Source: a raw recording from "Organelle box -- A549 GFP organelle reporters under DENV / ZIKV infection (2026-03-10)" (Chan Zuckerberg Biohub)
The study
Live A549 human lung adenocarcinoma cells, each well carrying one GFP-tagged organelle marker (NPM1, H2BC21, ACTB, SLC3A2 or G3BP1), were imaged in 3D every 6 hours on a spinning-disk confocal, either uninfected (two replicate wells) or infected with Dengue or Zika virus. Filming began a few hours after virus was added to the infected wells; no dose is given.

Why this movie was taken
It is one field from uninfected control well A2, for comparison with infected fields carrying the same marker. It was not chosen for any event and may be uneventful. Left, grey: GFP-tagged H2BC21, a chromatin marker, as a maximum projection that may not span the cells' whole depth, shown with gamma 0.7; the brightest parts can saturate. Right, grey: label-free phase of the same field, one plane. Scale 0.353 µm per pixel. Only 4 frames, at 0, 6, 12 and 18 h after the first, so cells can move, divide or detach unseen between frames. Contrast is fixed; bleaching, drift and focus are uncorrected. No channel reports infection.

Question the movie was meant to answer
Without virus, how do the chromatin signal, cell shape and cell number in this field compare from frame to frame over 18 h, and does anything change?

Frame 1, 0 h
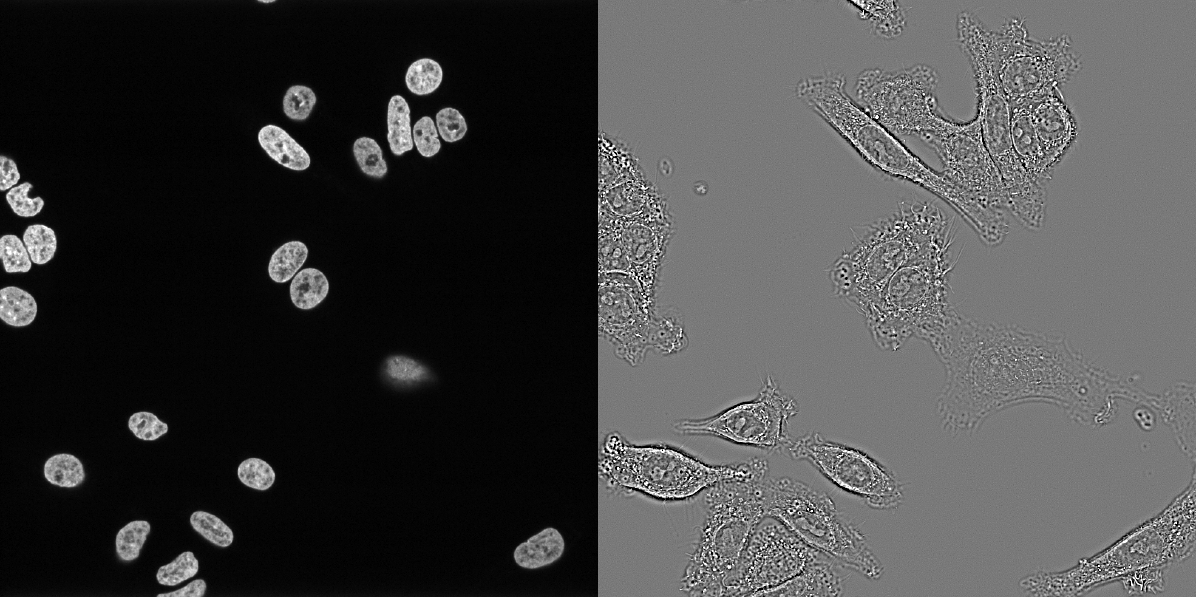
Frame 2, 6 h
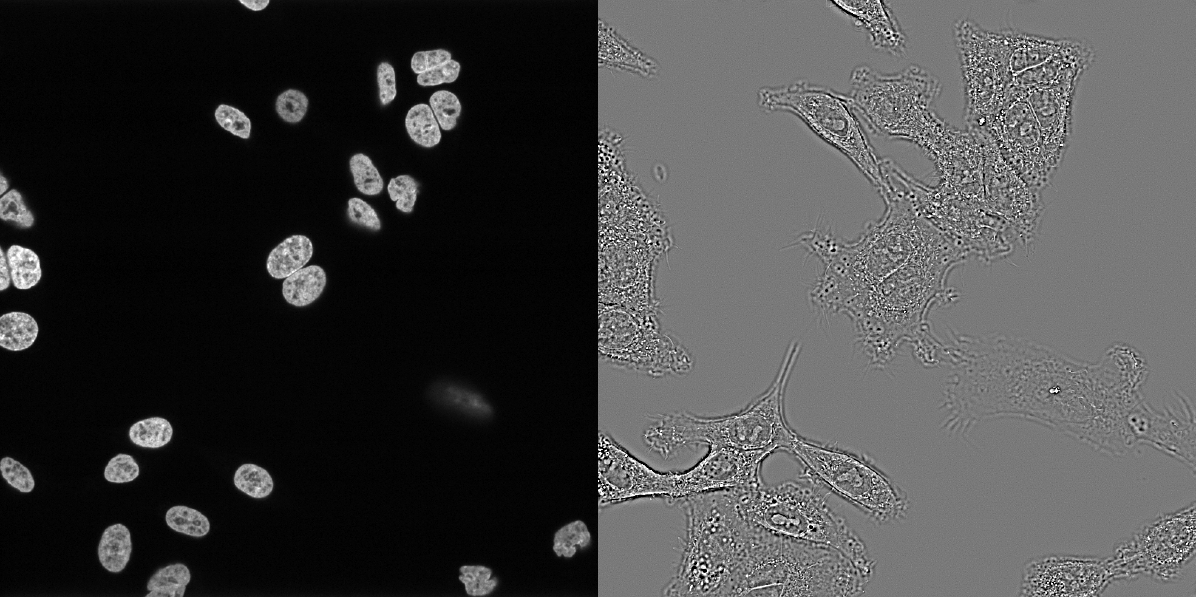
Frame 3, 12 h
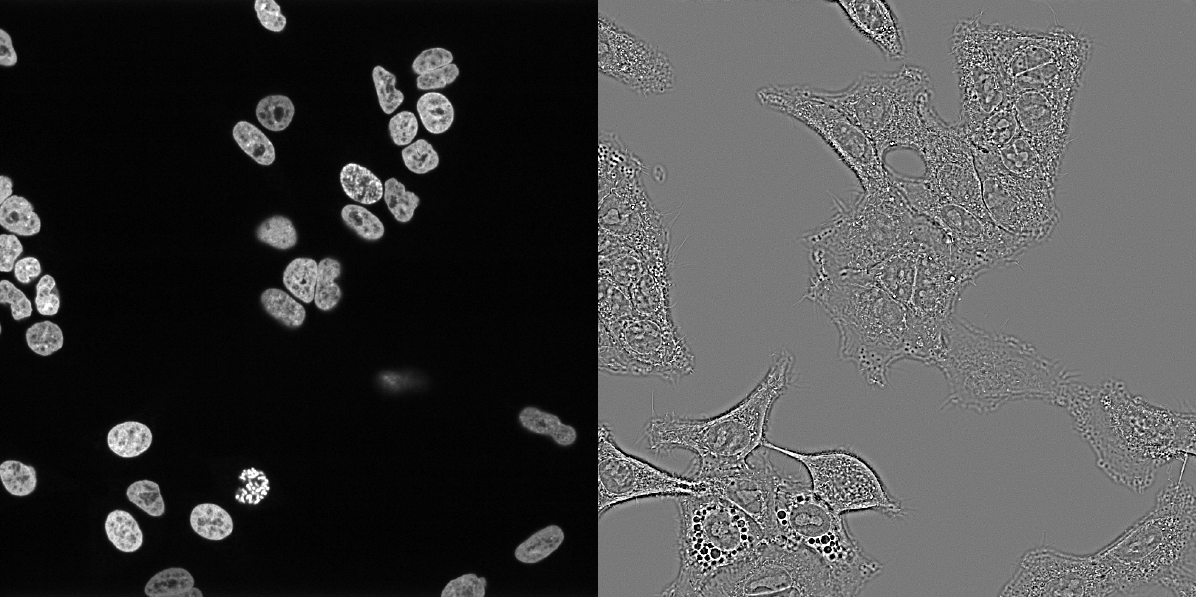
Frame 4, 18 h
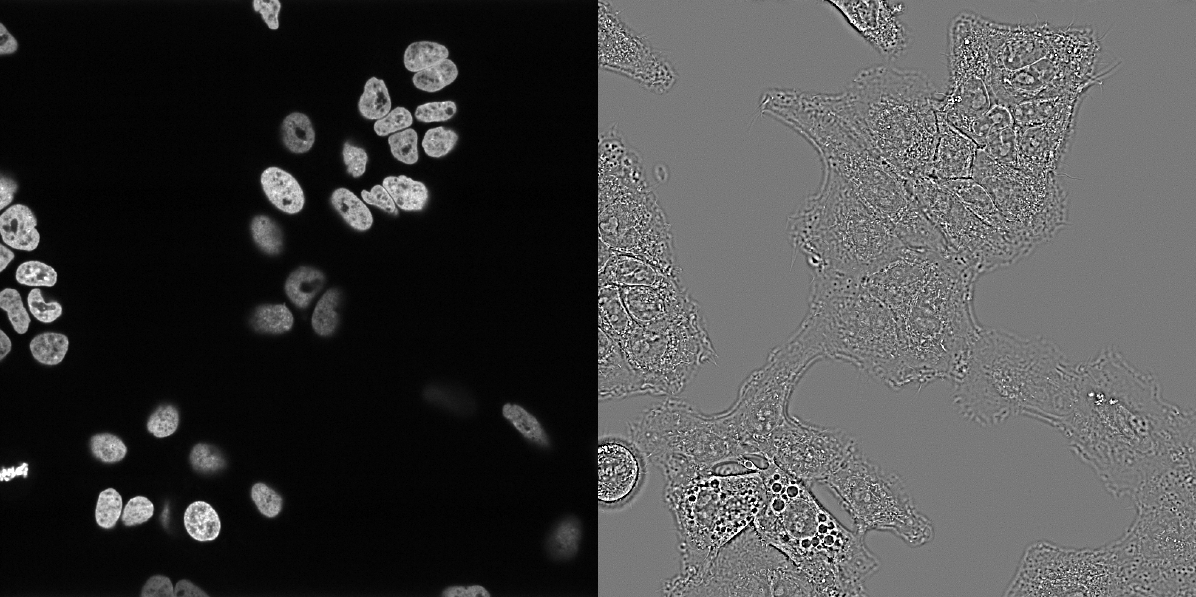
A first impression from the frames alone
Two neighbouring uninfected cells fill with large round bodies while their chromatin stays in interphase. Seen: a small cluster of round bodies in one cell and a few in its neighbour at 6 h. Both cells are packed with larger, dark-centred, bright-rimmed bodies around the nucleus at 12 h and still at 18 h. No other cell in the field develops them to this degree. Inference: fluid-filled vacuoles, such as swollen endosomes or macropinosomes, are more likely than lipid droplets, because the bodies have the opposite contrast to nucleoli in the same cells. The restriction to adjacent cells suggests an inherited trait (sisters), a shared local stimulus, or transfer between neighbours. The finding matters because vacuolation in infected wells could otherwise be read as a virus effect.

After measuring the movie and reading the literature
Two untreated neighbouring cells fill with vacuole-like bubbles
In one control field with no virus, two adjacent lung cancer cells filled with round, probably watery bubbles by 12 hours and neither had visibly died by 18 hours, so such bubbles alone need not mean virus infection.

First, what could not be tested: the identity of the bodies needs a focus series or lipid, fluid-phase and endosomal labels, and division needs frames minutes apart. None exists here.

Seen: two of two named adjacent uninfected A549 cells have ordinary cytoplasm at 0 h and are packed with round, dark-centred, bright-rimmed perinuclear bodies at 12 and 18 h. I counted 27 and 23 dark bodies at 12 h, against 4 and 3 at 6 h. A closed-rim detector gives 0, 0, 10 and 11 across the frames, all in these cells' area, with cores up to 2.7 µm. A second detector shows a fall from 15 to 7 between 12 and 18 h, so growth after 12 h is not established.

None of five other movies has such a cell by eye, and the closed-rim detector gives 0-3 hits per frame there, none above 1.8 µm. A looser detector separates less well (16 hits in one control frame against 25 here), and cells with rings of ~1 µm bodies occur. These two cells may be the extreme of ordinary variation.

Could processing have made it? The phase is one plane of a reconstruction, so its high-pass character can exaggerate rims and focus can change contrast. It cannot easily confine bodies to two cells in two frames beside normal cells. It could affect polarity: the 6 h cluster in the left cell is bright-centred. Vacuoles are therefore the best reading (~65%), because the bodies are dark where nucleoli are sharp and bright and vacuoles elsewhere are medium-like in refractive index; lipid droplets remain at ~25%. GFP haze does not help: it fails its 0 h control.

The sampled nuclei are interphase, but at 18 h the left vacuolated area holds two nuclei where there was one. The island's count favours division of that cell. Against this, summed signal is 26% too high, brightness is an unreliable sister test, and a maximum projection can overlay a neighbour's nucleus. I put division at ~55%; passage of vacuoles to both daughters is less certain. Why neighbours are affected is untested.

The record mentions none of this. The nearest opened source, a review, already says vacuolization can arise spontaneously; toxin-treated MDCK cells vacuolate around division; a drug vacuolates A549; Zika vacuolates neural progenitors. What is left is one instance in one control field, useful as a caution when reading infected wells.

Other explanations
1. Lipid droplets with defocused or inverted contrast (~25%). For: round, perinuclear, bright-centred bodies in the same cell at 6 h. Against: dark cores in the plane where nucleoli are sharp; droplets have high refractive index (abstract). Untested by dye or focus series.
2. Dilated ER or paraptosis-like vacuoles (~7%). Against: no death or condensation seen to 18 h. Untested by marker.
3. Imaging artefact (<3%). Against: two cells only, two frames, normal neighbours.
4. L did not divide; B (or an overlapping or immigrant nucleus) became the second nucleus (~45%). For: B's integrated signal of 44 resembles that nucleus's 50; the two nuclei sum to 111, 26% above L's 88; GFP is a maximum projection, so a nucleus at another height can appear inside L's outline; M's two presumed daughters differ 1.7-fold in brightness (0.171 and 0.291), so equal brightness is not a valid sister test. Against: B's mean would rise from 0.31 to 0.44 and L would lose ~30%, and the sliver and extra nuclei would need another source.
5. Why neighbours: sisters, local stimulus, transfer or chance. H2B and area match at 0 h, but so do other neighbours. Untested.
6. Virus spill-over or mycoplasma: untested; nothing here calls for it.

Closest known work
NEAREST: PMC5342458 (opened by passages), a review stating that vacuolization of cultured animal cells can develop spontaneously or after inducers and can be transient. Same: the phenomenon. Left as new: only this instance, two adjacent uninfected H2BC21-GFP A549 cells with a 6 h time course.
PMC3038859 (opened): toxin-treated MDCK cells vacuolate, recover and vacuolate again after cytokinesis. Differs: toxin; here the vacuoles precede any division, and division is not filmed.
PMC9267113 (opened): Jaspine B vacuolates and kills A549. Same cell line; drug-induced and lethal.
PMC9555206 (opened): 88% of ZIKV-positive neural progenitors had vacuoles; cites vacuolization in infected HeLa, fibroblasts and astrocytes. It is the effect this control could mimic; different cells.
PMC10669708 (opened): vacuoles have a medium-like refractive index; different cells and origin.
PMC6922317 (opened): lipid droplets and lipid-rich endosomes readily observable by refractive index.
PMC10803372, PMC6150535 (abstracts only): PIKfyve inhibition causes vacuolation; drug-induced.

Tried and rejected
Loose blob detector separated poorly: main 25 and 19 small-class hits at 12 and 18 h, but 16 in uninfected2_12 at 12 h; in its larger class main had 5 and 5, others 0-1. Solidity detector: main 16 and 8, others 0-3, but bodies fell from 12 to 18 h. Closed-rim test kept; it was designed after seeing the bodies, so it measures the difference rather than testing it blind. GFP exclusion failed its 0 h control. Sister test by H2B brightness failed because presumed sisters of the filmed prometaphase cell differ 1.7-fold. Not possible here: focus series, dyes, denser frames, all 31 control fields.

